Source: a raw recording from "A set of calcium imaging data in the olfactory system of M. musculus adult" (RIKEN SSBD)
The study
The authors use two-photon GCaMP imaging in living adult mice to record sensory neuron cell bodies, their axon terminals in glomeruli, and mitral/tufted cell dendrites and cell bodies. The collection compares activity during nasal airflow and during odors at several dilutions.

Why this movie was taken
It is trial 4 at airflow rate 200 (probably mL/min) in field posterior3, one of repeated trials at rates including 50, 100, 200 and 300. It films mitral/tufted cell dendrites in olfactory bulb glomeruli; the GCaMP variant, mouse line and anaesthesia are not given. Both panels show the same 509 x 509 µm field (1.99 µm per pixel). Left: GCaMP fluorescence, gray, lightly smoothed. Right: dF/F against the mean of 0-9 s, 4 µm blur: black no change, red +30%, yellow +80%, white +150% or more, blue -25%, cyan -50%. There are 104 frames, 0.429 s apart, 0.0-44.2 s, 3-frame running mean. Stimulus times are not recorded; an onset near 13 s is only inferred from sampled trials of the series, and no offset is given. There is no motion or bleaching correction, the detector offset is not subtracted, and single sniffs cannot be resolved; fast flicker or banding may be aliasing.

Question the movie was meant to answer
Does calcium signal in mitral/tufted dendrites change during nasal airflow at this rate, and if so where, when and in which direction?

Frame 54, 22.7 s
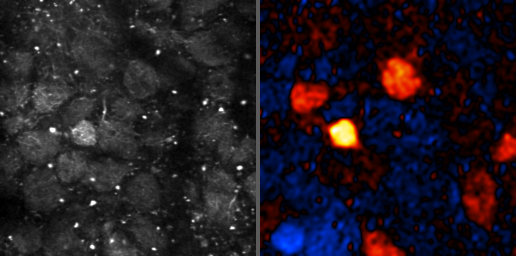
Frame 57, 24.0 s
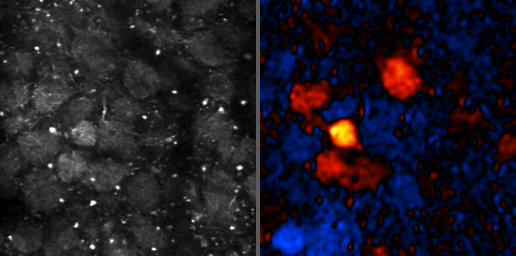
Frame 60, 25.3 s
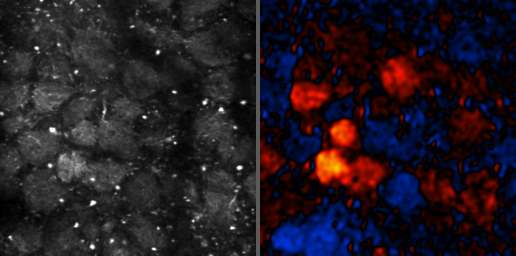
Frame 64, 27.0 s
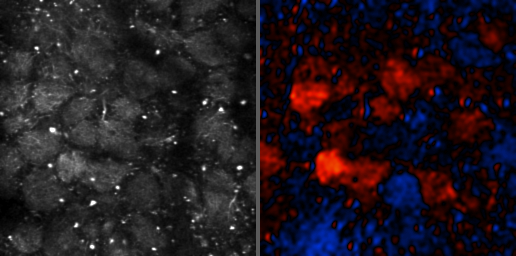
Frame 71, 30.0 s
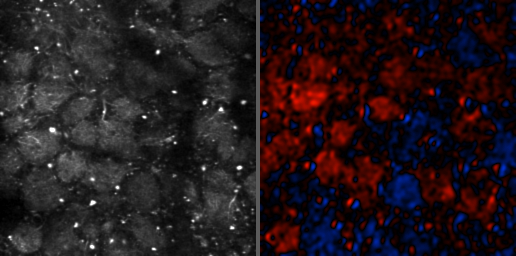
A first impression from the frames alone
A second excitation wave in glomeruli that were weak in the first wave, starting as the persistent channels collapse. Seen: tufts in the rounder glomerulus rise from near baseline at 22.7 s to about 54% at 25.3 s, and its elongated neighbour reaches about 17%, while the small glomerulus falls from 110% towards 6%. The notes report the same pair at the same time in three repeat trials. Inference: this is an airflow-offset response, or excitation released when inhibition from first-wave channels ends. The opposite ranking of these channels in the two waves would suggest that the bulb encodes the start and end of flow in different glomeruli. The background does not mention an offset response.

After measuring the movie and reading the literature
A smell-map unit responds when airflow apparently stops
In one mouse's smell centre, one glomerulus that barely reacts when nasal air apparently starts lights up about ten seconds later, probably because the air stops, with the same timing in all six recordings examined across four airflow rates.

The decisive tests cannot be run here: no valve times, one apparent flow duration, no breathing record, and no sensory-axon imaging of this field. What follows separates what is seen from the cause.

Seen. The rounder glomerulus A sits at 1% until 22.7 s, climbs to 77% at 25.3 s against a baseline SD of 4%, and halves in 2.6 s. The rise recurs in 6 of 6 movies of one field (three at rate 200, one each at 300, 100 and 50), peaking at 24.9-25.3 s with 65-97%. Thirty matched steps at other times give -10 to +8%. Regions rising more than 25% number 2-7 per movie and none in the 30 nulls. Tufts stay sharp. Running averages blur timing by about 0.4 s but could not create this.

Was A weak at onset? Raw, it shows 20-41%. With the local surround removed this falls to baseline level in 5 of 6 movies, but at rate 50 a small response remains (9-17%). Its neighbour B does not fit the description: its raw first wave exceeds its second in 6 of 6.

Cause, inferred. In the four 200/300 movies, three persistent glomeruli (small bright, right edge, right oval) fall as A rises, all near 23-24.5 s. Opposite changes together point to an external event, most simply flow ending. This is not visible in the 100 and 50 movies, the top bright glomerulus shows it in only 2 of 4, and the bottom glomerulus at low rates starts rising near 20 s, too early.

The rate series argues against release from inhibition by the persistent channels. At rate 50 the small bright glomerulus falls only 5 points, yet A rises 82; at 300 it falls 129 and A rises 67. That is one movie per rate. Rebound remains possible, more so for smaller late risers, several of which sit below baseline beforehand. Pressure, air change and breathing cannot be told apart.

Opposite coding of start and end is too strong. The inverse relation among quiet blocks holds in four movies (rho -0.40 to -0.48), is marginal at 100 and reverses at 50. More regions rise late at low rates, so weak rate dependence applies to A, not to the field.

Odour OFF responses are known in 2% of responding glomerular regions, with a duration test (PMC3578271). New here, if it holds, is airflow as the stimulus and mitral/tufted tufts as the site. I found no such report, but the probable source, Iwata et al. 2017, could not be opened and may show it.

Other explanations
1. Release from inhibition by the collapsing persistent channels (first reader's alternative), about 0.05 as main cause. Against: in the rate-50 movie the small bright glomerulus is at 27% and falls 5 points, and the field mean is below baseline, yet A rises most (82); at 300 it falls 129 and A rises 67. That contrast rests on one movie at each rate. Unseen or deeper inhibition is not excluded.
2. Post-inhibitory rebound: about 0.15. A is 1-7% above baseline during flow in four movies but 4-5% below in two, and surround-subtracted minima reach -5 to -11%, so mild suppression is possible. Several smaller late risers are below baseline beforehand: x63,y66 and x16,y162 in 6 of 6, x180,y190 in 6 of 6. Rebound may explain those better than A.
3. Odour, room or line air reaching the nose at offset: about 0.3. Overlaps the best explanation; weak rate dependence fits it too. Untested.
4. Delay timed from flow onset: about 0.1.
5. Changed or resumed breathing at offset: about 0.1; not recorded.
6. Acquisition, processing or display artefact: <0.02. A 3-frame running mean blurs timing by about 0.4 s but cannot make a 10 s delayed, local, repeated rise. Two-photon slices one plane, so out-of-plane spill may feed A's raw first wave; the surround test covers it only in part. These are whole recordings, not averaged trials or projections; dF/F normalisation inflates size in dim areas, but the rise is visible in raw gray.
Probabilities overlap because 2, 3 and 5 can all be triggered by flow offset.

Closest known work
Nearest: PMC3578271 (opened). Mouse two-photon imaging; 2% of responding glomerular regions and 3% of juxtaglomerular cells gave OFF responses to odour, and varied duration proved offset locking. Same: transient excitation tied to stimulus end, distinct from ON units. Left as new here: nominally odourless airflow as the stimulus, M/T tufts as the element, weak dependence on rate. Missing here: their duration test.
PMC6397952 (opened): some M/T cells prefer odour decrements; total flow held constant.
PMC3610170 (opened): M/T imaging; offset 'responses' in awake mice can come from sniff bursts, a caution.
PMC13116878 (opened): cites airflow-driven glomerular responses; no OFF map in passages read.
PMC3027679 (opened): rat M/T cells, odourless nasal airflow on versus off; no offset excitation in passages read.
PMC8059884, PMC8127944, PMC11908152 (opened): no airflow OFF response in passages read. PMC4219419 (opened): no match to search words.
PMC2603598 (abstract only): Drosophila mushroom-body responses to airflow changes. PMC8691435 (abstract only): clean-air glomerular code in the honey bee. Cross-species leads.

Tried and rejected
Drift and focus: at most 0.9 px, corrected, event unchanged. Lateral spill: A's second wave stays 58-87% after surround subtraction. Disinhibition by persistent channels: fails at rate 50. Opposite ranking: onset versus offset step over all blocks rho -0.53 to -0.71 at 200/300, -0.37 at 100, -0.11 at 50; in blocks near baseline beforehand -0.40 to -0.48 in the four 200/300 movies, -0.15 (p 0.05) at 100, +0.16 at 50. Rejected as a rule: clear in 4 of 6 movies, and neighbouring blocks are not independent, so the p values are optimistic. B also contradicts it. Rate independence as a general property: rejected, since 7 regions rise >25% at 50 and 5 at 100 against 2-3 at 200/300. A check's block classes were biased by a constant in F0 and replaced by a check. Broken-line timing of small bright and top glomeruli at low rates was unreliable and not used.

